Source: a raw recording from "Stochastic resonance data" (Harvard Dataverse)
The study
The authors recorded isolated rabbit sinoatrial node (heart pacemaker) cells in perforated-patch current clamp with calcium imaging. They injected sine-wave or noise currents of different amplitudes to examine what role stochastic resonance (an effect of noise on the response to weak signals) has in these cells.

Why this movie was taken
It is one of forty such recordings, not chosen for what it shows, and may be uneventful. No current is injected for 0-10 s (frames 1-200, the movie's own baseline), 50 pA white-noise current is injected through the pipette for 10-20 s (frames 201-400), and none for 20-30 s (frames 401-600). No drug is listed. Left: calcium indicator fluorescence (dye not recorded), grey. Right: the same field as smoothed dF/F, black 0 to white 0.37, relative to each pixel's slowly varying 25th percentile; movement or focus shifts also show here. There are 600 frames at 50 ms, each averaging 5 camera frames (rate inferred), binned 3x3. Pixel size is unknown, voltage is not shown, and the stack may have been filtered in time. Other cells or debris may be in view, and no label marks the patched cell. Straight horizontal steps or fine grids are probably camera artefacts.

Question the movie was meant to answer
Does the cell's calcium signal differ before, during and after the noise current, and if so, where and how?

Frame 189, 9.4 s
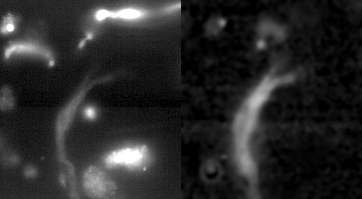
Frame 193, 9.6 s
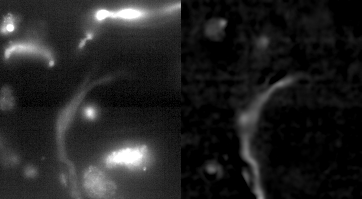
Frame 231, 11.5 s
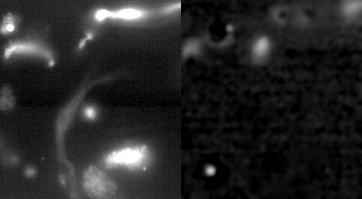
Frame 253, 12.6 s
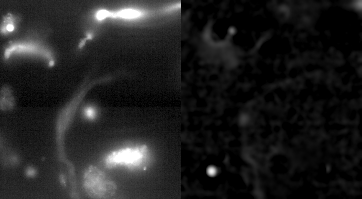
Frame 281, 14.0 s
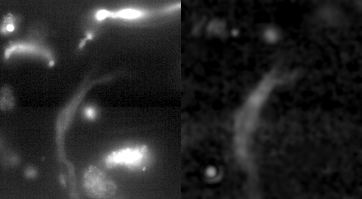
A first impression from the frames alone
Weak releases may follow a hidden rhythm of about 0.5 s, with full beats skipping cycles. Seen: in the run-up to the 9.5 s beat, local releases come near 7.5, 7.9, 8.3 and 8.8 s, and the cell-wide rise starts near 9.4 s. Early in the noise, faint or partial rises come near 10.6, 11.2 and 11.7 s, before the beat at 12.4 s. At the end they come near 28.4, 28.8 and 29.25 s. Most of these gaps are 0.4-0.7 s. The faded rise at 18.3-18.4 s comes about 1.1 s after one beat and 0.3 s before the next. Inference: a faster subthreshold Ca2+ or membrane oscillation may keep running while only some cycles reach threshold. The 1.5-1.7 s beat intervals under noise would then be about three cycles and the 1.2 s interval about two. Skipping at multiples of a hidden period is what stochastic resonance predicts for a weak rhythm helped by noise, and the notes treat these small releases only as separate failures. Weaknesses: events are few, several barely exceed flicker, the 10.6 s rise may be focus, sites differ, and so short a period divides almost any interval roughly.

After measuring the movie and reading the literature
Faint half-second calcium rhythm; beat skipping not shown
In one slow heart-pacemaker cell, before any current was injected, faint calcium rises ran along the cell about every half second in a loose rhythm, but the cell's full beats were not shown to fall at whole-number multiples of that period, and during the noise the timing of events seems to follow the injected current instead.

The tests the claim most needs, subthreshold voltage and the injected current, could not be run: neither trace is in these files. The beat-multiple test could be run and gave no support.

The small events are real. Each listed rise is a whole-cell peak of about 0.02-0.07 dF/F, against 0.3-0.5 for full beats. They are mixed: local releases at different sites, faint rises along the cell, and one travelling wave at 29.3-29.9 s.

Before the current, in one pause of one cell (14 events), calcium has a dominant 2.1 Hz peak. It exceeds autoregressive noise (0 of 300) and random pulse trains (p about 0.001), appears in 6 of 6 segments and is absent from background. The ends move together within about 50 ms, and scattered light fades within 10-15 pixels. But event times fit no fixed grid (p 0.24), gap regularity is unremarkable given a 0.2 s dead time (p 0.125), the after-noise peak is half as strong and contaminated by background, and 0 of 3 other testable movies show it above background. A membrane oscillation coupled to calcium release is a natural cause, untested.

Whole-cycle skipping is not shown. Eight beat intervals do not gather at multiples of any 0.35-0.8 s period (p 0.52). Power is only 13% at 0.1 s jitter, so a precise clock is disfavoured but a loose one is not excluded.

There is a simpler account of timing under noise. Across six movies, events in 10-20 s coincide (0 of 5000 random shifts), but not in 0-10 s (p 0.46). This survives leaving out any movie and 9 of 9 settings, and background does not show it. Singly, only 2 of 5 movies match this one significantly, and one also correlates with it before noise. I infer that one waveform was reused; the idea came after seeing the data.

Skipping does occur once elsewhere: recording 610, beating every 0.54 s, fails once at 3.76 s, leaving a partial rise and a 1.00 s interval.

Could processing produce this? Averaging to 50 ms, duplicated frames and temporal filtering widen pulses and blur timing but would not put 2.1 Hz in the cell and not the background. The display dF/F was not used. The reader's chosen runs overstated regularity: 8 of 9 gaps in them are 0.4-0.7 s, against 8 of 13 and 6 of 12 overall.

The nearest opened paper is the source, PMC13174630, with coupled subthreshold voltage-calcium fluctuations and a model resonance near 2 Hz. What is left is modest: a loose rhythm in one rarely beating cell.

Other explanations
A. Hidden 0.5 s clock with beats at whole multiples (first reader). For: the 2.1 Hz peak; a fit to 5.5-9.1 s predicts a peak at 9.28-9.41 s, near the onset of 1 beat (chosen afterwards). Against: 0.475 s divides noise-time intervals of 1.70, 1.52, 1.60, 1.49, 1.21 s into 3.6, 3.2, 3.4, 3.1, 2.5; interval test null, but low power if jitter is 0.1 s. A precise clock about 3%; a loose one biasing beats about 12%.
B. Random local releases with a refractory period. For: gap regularity p 0.125 with dead time, no fixed grid. Against: spectral peak beats the dead-time null (p 0.0005); row median keeps it; ends move together. About 35% for the pre-noise peak.
C. Focus, flicker, movement or scattered light. Against, before noise: no background peak, scatter gone by 10-15 px. For: one control object has 0.105 at 2.35 Hz; brightness dip at 16.3-16.5 s; cell-background r 0.29 before, 0.55 during and 0.46 after noise. About 8% before noise; likely contributes after it.
D. Averaging or filtering of the raw stack, see full report. About 2%.
E. During noise, timing driven by the injected waveform: favoured, about 90%, current not seen.

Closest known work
Nearest: PMC13174630 (opened), the source paper: coupled subthreshold Vm-Ca fluctuations and ~2 Hz sensitivity in the model. Left as new: a measured loose 2.1 Hz Ca2+ rhythm in 1 rarely beating cell before noise, and the apparent sharing of event times between recordings.
PMC8063038 (opened, passages): guinea pig; FFT and autocorrelation found NO rhythm of voltage, Ca2+ or local releases in dormant cells at baseline. Differs: rabbit, rarely firing cell, weak peak.
PMC6121616 (opened, passages): review; roughly periodic local releases by FFT in permeabilised rabbit cells. Same kind of rhythm, no intermittent beats.
PMC9780451 (opened, passages): model; Ca-oscillator cells give subthreshold Vm oscillations; weak coupling gives alternations or subthreshold oscillations.
PMC3695077 (opened, passages): fast regular rabbit cells; local releases relatively synchronous at distant sites, no failures.
PMC4337365 (opened, word search only): no passage on skipping found.
PMC9059386, PMC9730041, PMC5612473: not opened, leads only.

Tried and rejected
Beats at multiples of one period: no support, low power at realistic jitter. Fixed-grid phase test of weak events: not above chance. Focus, background or scatter as the source of the pre-noise peak: disfavoured. After-noise rhythm as independent confirmation: rejected. Repeat of the rhythm in 575, 612, 617: not found above background; half-size rhythm would be missed. 604 and 610: beats leave too little quiet time. Raw-trace correlation between movies: mixed; 578-575 r 0.34 and 578-604 r 0.33 in noise, but 578-604 also 0.30 before noise. Full beats only, 578 against 575/612/617: 4 of 6 coincide, p 0.053.

